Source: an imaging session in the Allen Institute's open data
# The neuron that fired after rewards but never earned one

One neuron in this mouse's motor cortex looked ideal for driving a machine. It produced long, bright calcium signals that more than doubled its resting fluorescence. Late in the session it was given control of a water spout, and in 25 trials it earned nothing.

The preceding hour suggests why. The neuron was most active just after the mouse had been drinking, when the spout was pulled away. Most of its best signals followed success, and it was now being asked to supply the cause.

Another neuron had held control before it, and that one showed no sign of learning either. The session therefore shows one patch of motor cortex when conditioning fails to take hold. It answers the spout's movements, carries a trace of them for several seconds, and changes state when the mouse drinks. But neither controlling neuron produces more of the activity that pays.

## The circuit and the task

The cells lay 125 micrometres deep in primary motor cortex, in upper layer 2/3, in a four-month-old female mouse. Neurons in this layer combine sensory input with signals about movement and pass the result to deeper output neurons. The mouse carried the red calcium indicator jRGECO1a in cortical neurons, in a type of line that mainly labels pyramidal cells (Dana and colleagues, PLoS One, 2018). It had also been prepared for imaging noradrenaline axons. The signals here are taken to come from cortical cell bodies, though no images were available to confirm this.

Twenty hand-picked cells were followed at about 19 frames per second for 58 minutes. Activity is given as brightness above a cell's resting level, so 100% means a doubling. Four cells had strong, clean signals. The other 16 were fainter and are often treated together below.

Each trial began with the spout withdrawing to its starting place, and a sound. Whenever the controlling neuron grew bright enough, the spout stepped about 0.7 millimetres toward the mouth. About nine steps within ten seconds, followed by a lick, released water. The "first neuron" held control for 274 trials and the "second neuron" for the last 25.

In the published form of this task, mice raise the chosen neuron's activity and their success rate within tens of trials (Daie and colleagues, bioRxiv, 2026). There the spout starts to move when the neuron passes its median brightness. The rule here was much harsher. The first neuron had to rise 70 to 90% above rest, and more once its fluorescence had faded, which it did only a few percent of the time.

## Thirty rewards did not strengthen the first neuron

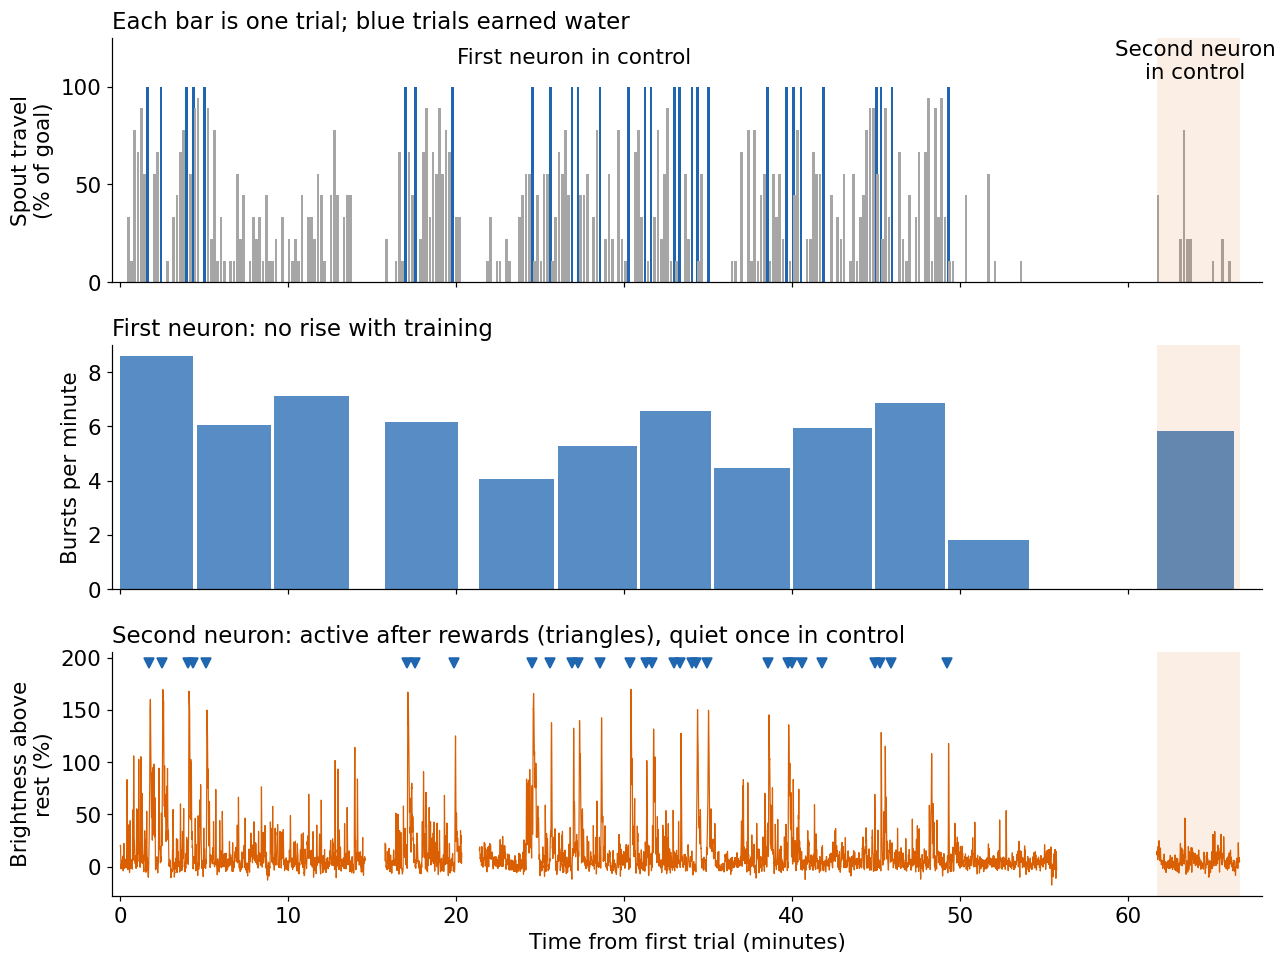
The first neuron fired in brief bursts, about 0.3 seconds wide, roughly six times a minute. A burst here means a calcium peak at least 60% above rest, and the typical one reached 89%. Most only nudged the spout. It moved on 206 of 274 trials but delivered water on just 30, or 11%. Of those successes, 26 ended with a burst, usually an exceptional one, with a median height of 167%.

At first sight the mouse improved. Among the 248 trials up to the last reward, the first half brought 10 rewards and the second half 20. But the experimenters had meanwhile roughly doubled the spout's sensitivity. The neuron itself went from 6.4 to 5.8 bursts per minute, with no reliable trend. Counting only larger bursts gave the same answer.

Nor did the bursts depend on being useful. They came at 5.8 per minute after control had passed to the second neuron. Their one deep lull, 1.8 per minute, fell in the five minutes after the last reward, while the first neuron was still in control.

The simplest reading is that these bursts were part of the cortex's ongoing activity, and water arrived when one happened to be large. One possible obstacle was scarcity: one reward every minute or two, and no feedback for small rises in activity. That explanation is a guess, since this session contains no easy version of the task for comparison.

## The second neuron fired when drinking was cut short

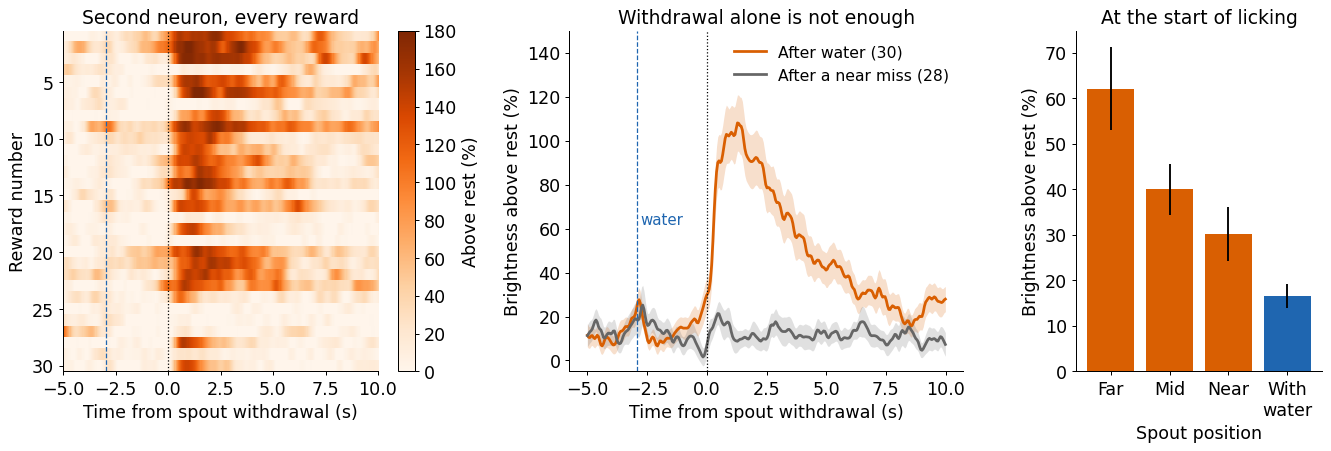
The second neuron did little when water arrived. During drinking it sat at 12% above rest, about its average for the session. Then, 2.9 seconds after each reward, the spout withdrew for the next trial. The neuron reached half its peak in about 0.3 seconds and stayed above that level for more than three seconds.

The response was nearly all or none. After 22 of the 30 rewards it averaged 130% over two seconds. After the other eight it never averaged more than about 20%. Three fainter cells joined in, rising by 20 to 49%.

The withdrawal was not enough by itself. On 28 near misses the spout had come at least seven steps and retreated almost as far, with the same sound. The neuron stayed at 12%, against 97% across all rewarded trials. Only 5 of 265 trial starts after a miss brought a large response. Brain movement is also an unlikely cause, because the image shifted by only about 0.6 micrometres at these moments and larger shifts did not bring larger signals.

Dry licking offers a clue. On 71 occasions the mouse touched the spout with its tongue before any water was due. The second neuron responded more strongly the farther away the spout was: 62% at the longest reaches, 40% at middle distances and 30% when it was close. Licks that brought water, with the spout closest of all, gave 17%. The trend among dry licks held, modestly, after allowing for time in the session (p = 0.04).

My guess is that this cell belongs to a group active during effortful reaching with the tongue or jaw, such as licking after a vanishing spout. No video was available to check this, and the licks on record do not explain the all-or-none pattern. The mouse was still licking in the last second before 28 of the 30 withdrawals. The response was no larger on the ten where the tongue touched the spout just as it left (95% against 98%). Misses on which the mouse had recently licked did not produce it either. And because withdrawal always followed water by the same delay, grooming or some other sequel to drinking remains possible.

## Once in control, the second neuron had lost its triggers

The ten seconds after those 30 withdrawals made up 9% of the recording. They held 61% of the second neuron's strong activity, meaning time spent more than 70% above rest. Up to the last reward, the neuron was that active 5% of the time. During its five minutes in control it never sustained that level. Brief crossings of its threshold, about 60% above rest, moved the spout on 8 of 25 trials, and the tongue never made contact.

The handover did not silence it. The cell had already gone quiet when rewards stopped, 12 minutes earlier. Its two strong triggers were interrupted drinking and licking at a reachable spout, and both required something else to bring the spout near first. The first neuron had been doing that job.

Water itself was not essential. Replayed through the same rule, the second neuron's earlier activity would have won 22 of the 30 trials after a reward, but also roughly 30 of the 216 after a miss, mostly ones with dry licking. Of the 34 in that group on which the spout never moved, it would have won only one.

This trap is probably not the whole story. The withdrawal response had been weakening, from 117% over the first ten rewards to 71% over the last ten, perhaps as thirst eased. The mouse may have lost interest, for it never touched the spout after its last drink, though the spout seldom came within reach. The cell's resting brightness had also faded by 16%, against 7% for the typical cell, which made a fixed threshold harder to reach. And 25 trials is a short test. Even so, a neuron's overall activity may be a poor guide to whether an animal can call on it.

## The neighbours answered the spout

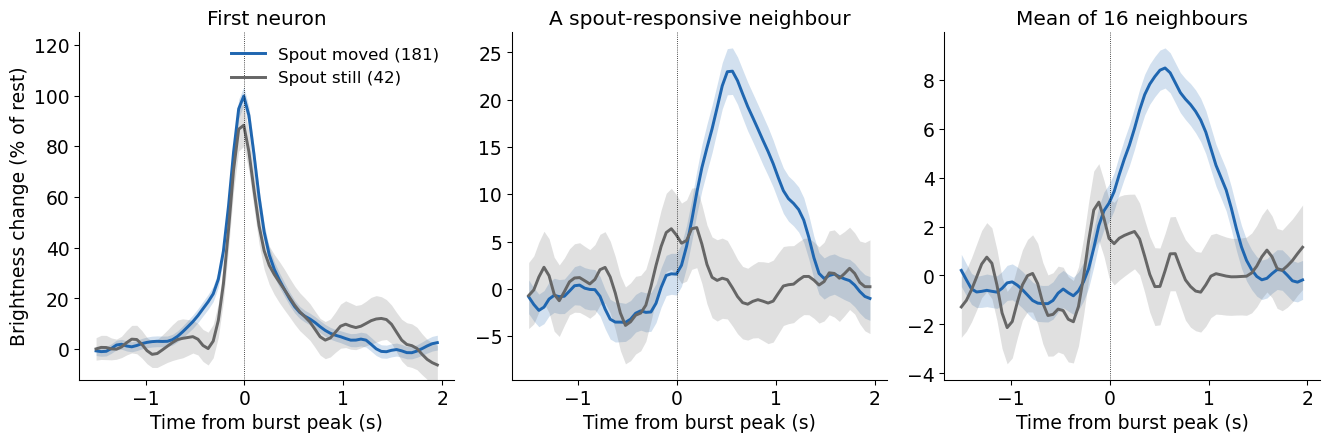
About half a second after a burst in the first neuron, much of the field brightened. This looks like one cell recruiting its neighbours. But the burst also moved an object toward the mouse's face, and the session allows the two explanations to be separated.

Forty-two bursts came when they could not move the spout: a few between trials, and most during pauses in the task or after the handover. They peaked as high as 181 bursts that did move it, at 97% and 99% respectively, though from a slightly higher starting level. The 16 fainter neighbours rose by 7.8% after bursts that moved the spout and by 0.8% after those that did not. One clear follower rose by 20% and 1%. In all, 14 of the 19 other cells responded significantly more when the spout moved. Only a small rise at the instant of the burst, about 3%, was common to both cases.

The converse also held. On 55 occasions a mere flicker of the first neuron triggered a single step, and the neighbours still rose by 4%. They rose by 5% on the nine isolated movements caused by the second neuron, so they remained responsive after the handover.

The response began quickly, reaching half its height within about 0.2 seconds of the step. It averaged 7.1% over all isolated spout movements, 6.7% when no lick touched the spout, and 6.9% when the brain shifted less than half a micrometre. Seventeen neighbours brightened and two dimmed. The many small rises may partly reflect the shared glow of surrounding axons and dendrites, so they should not be counted as 17 firing cells.

Here, then, the main route from one neuron to its neighbours ran outside the head, through the motor and back through the senses. Touch or sound could carry it, as could the mouse's quick reaction to either. In the published task, a pole on the spout reports its approach to the whiskers. In other work, stimulating whisker sensory cortex rapidly excites some layer 2/3 neurons in whisker motor cortex and then inhibits the layer (Sreenivasan and colleagues, Neuron, 2016). A similar input is plausible here. Weak local connections from the first neuron could easily go undetected in 20 cells.

## Each advance of the spout hushed a waiting cell for seconds

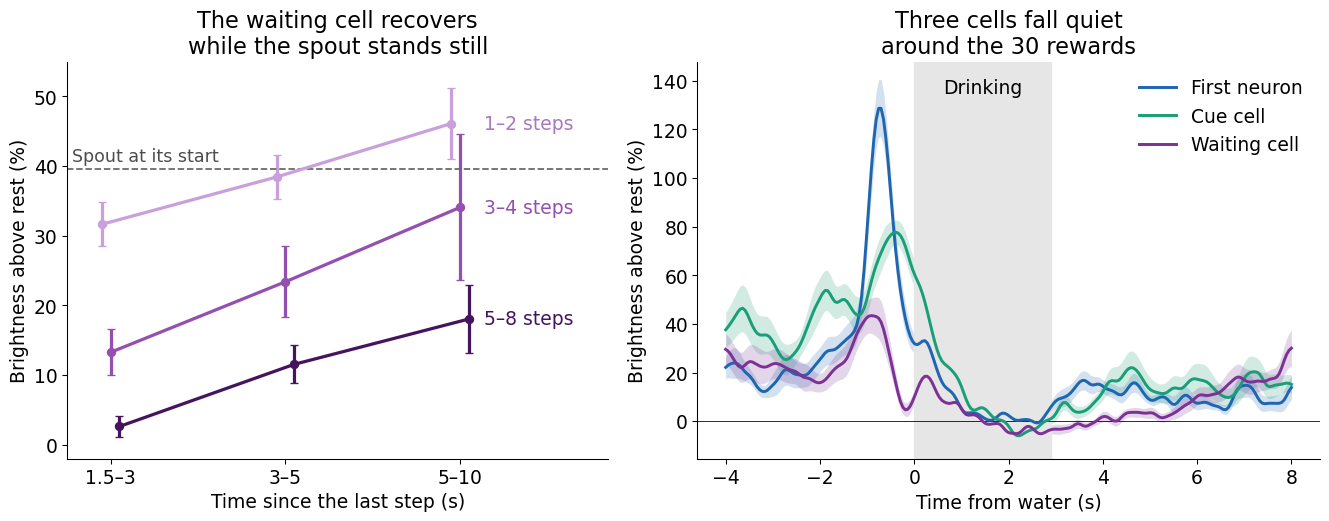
One strong cell ran opposite to most of the field. This "waiting cell" was busiest before the spout had moved. With the spout standing at its starting place, it averaged 40% above rest. After one or two steps it averaged 34%, after three or four 16%, and after five to eight only 9%. These values come from moments at least 1.5 seconds after the last step. The decline appeared in both halves of the session, and before any lick had touched the spout.

This looks like a gauge of the distance to water, but much of it wore off while the spout stayed put. On 39 trials the spout made a long halt after three or more steps. The cell stood at 3% between 1.5 and 3 seconds after a step, and had climbed back to 25% once five seconds had passed. A suppression that builds with each step and fades over three to four seconds described the cell as well as the spout's position did. Allowing for it shrank the effect of position from about six percentage points per step to about two.

The cell therefore carried a short-lived trace of the spout's advance, and at most a weak signal of where the spout stood. It could follow a posture, or an idle state that the mouse abandons when the spout moves and then drifts back into, with local inhibition doing the silencing. The first neuron showed no such gradient. It burst about six times a minute both with the spout at its start and with it close, and somewhat more often in between.

Among the neighbours, the waiting cell also gave the clearest warning of a burst. Between 0.5 and 0.2 seconds before the first neuron peaked, it stood at 48%, against 33% at comparable quiet moments. Earlier than that, the neighbours revealed almost nothing. On held-out data, their combined activity 0.5 to 1 second beforehand picked out a coming burst 52% of the time, where guessing gives 50%. The bursts may arise from a brief shared input. These cells showed no sign of a long preparation.

## The cell that had earned the water fell silent during drinking

Between 1 and 2.5 seconds after water arrived, the first neuron fell to 1% above rest, from 20% a few seconds before the reward. The waiting cell fell from 25% to about zero. So did the fourth strong cell, a "cue cell" that normally answered the start of each trial, which had stood at 37%. Six of the 20 cells were significantly suppressed during drinking and none was significantly excited. The second neuron and several faint cells held their level, so this was not a uniform dimming of the image. Water need not be the whole cause, since dry licking also left the three cells low, at 9%, 2% and 11% respectively.

The effect outlasted the drink. On the trial after a reward, the first neuron produced 3.6 bursts per minute, against 6.5 after a miss. A preceding spout approach does not explain this, because trials after misses in which the spout came at least halfway had 7.6. The cue cell's response to the next trial start shrank from 22% to 9%.

The mouse never succeeded twice in a row. It won none of the 30 trials after a reward, and 30 of the 216 trials that followed a miss in the same period (p = 0.03). Bursting recovered after about 15 seconds, but it did not overshoot. The rate was 6.3 per minute in the following minute, against 7.4 in the minute before the reward.

The two controlling neurons thus seem to belong to different behavioural states. The first was active while the mouse waited, and the second in the aftermath of drinking. A switch between those states, through inhibition or a loss of excitatory drive, would explain why each reward briefly made the next one less likely. It need not prevent learning in general, but it left little chance to repeat a success at once.

## The cells kept their roles

Against this failure to learn, the cells' preferences were steady. The pattern of responses across the 19 neighbours was nearly the same in early and late halves of the session, with correlations of 0.95 for spout steps, 0.93 for trial starts and 0.97 for withdrawal after water. A few strong cells weigh heavily in those figures, but rank correlations were still about 0.8.

The cue cell answered trial starts with 26%, 23%, 20% and 22% in the four successive runs, including the last, in which no water came. It responded by 17% even when the spout had nowhere to withdraw from, which points to the sound. It also answered spout steps, by 31%. Across cells, trial starts and steps evoked much the same pattern (correlation 0.93, or 0.7 by rank), whereas withdrawal after water evoked a different one (0.20 with the step pattern). One group seems to register that something has happened, and another takes over when drinking ends.

Some of this organisation persisted with no task at all. In about two minutes of imaging after trials had stopped, the first neuron produced 15 bursts, close to its usual rate. It still fluctuated with the cue cell, with a correlation of 0.22 against 0.29 during the task. Across all pairs, coupling was weaker in these pauses and only moderately similar to that in the task (correlation 0.43), though so short a sample is noisy.

All of this comes from 20 chosen cells in one mouse on one day, and unseen neurons may have changed. The cells in view kept their existing relations to sound, spout and drinking, and the machine inherited those relations. It received occasional bursts from the first neuron, and from the second it needed activity that mostly appeared once water had already been won.

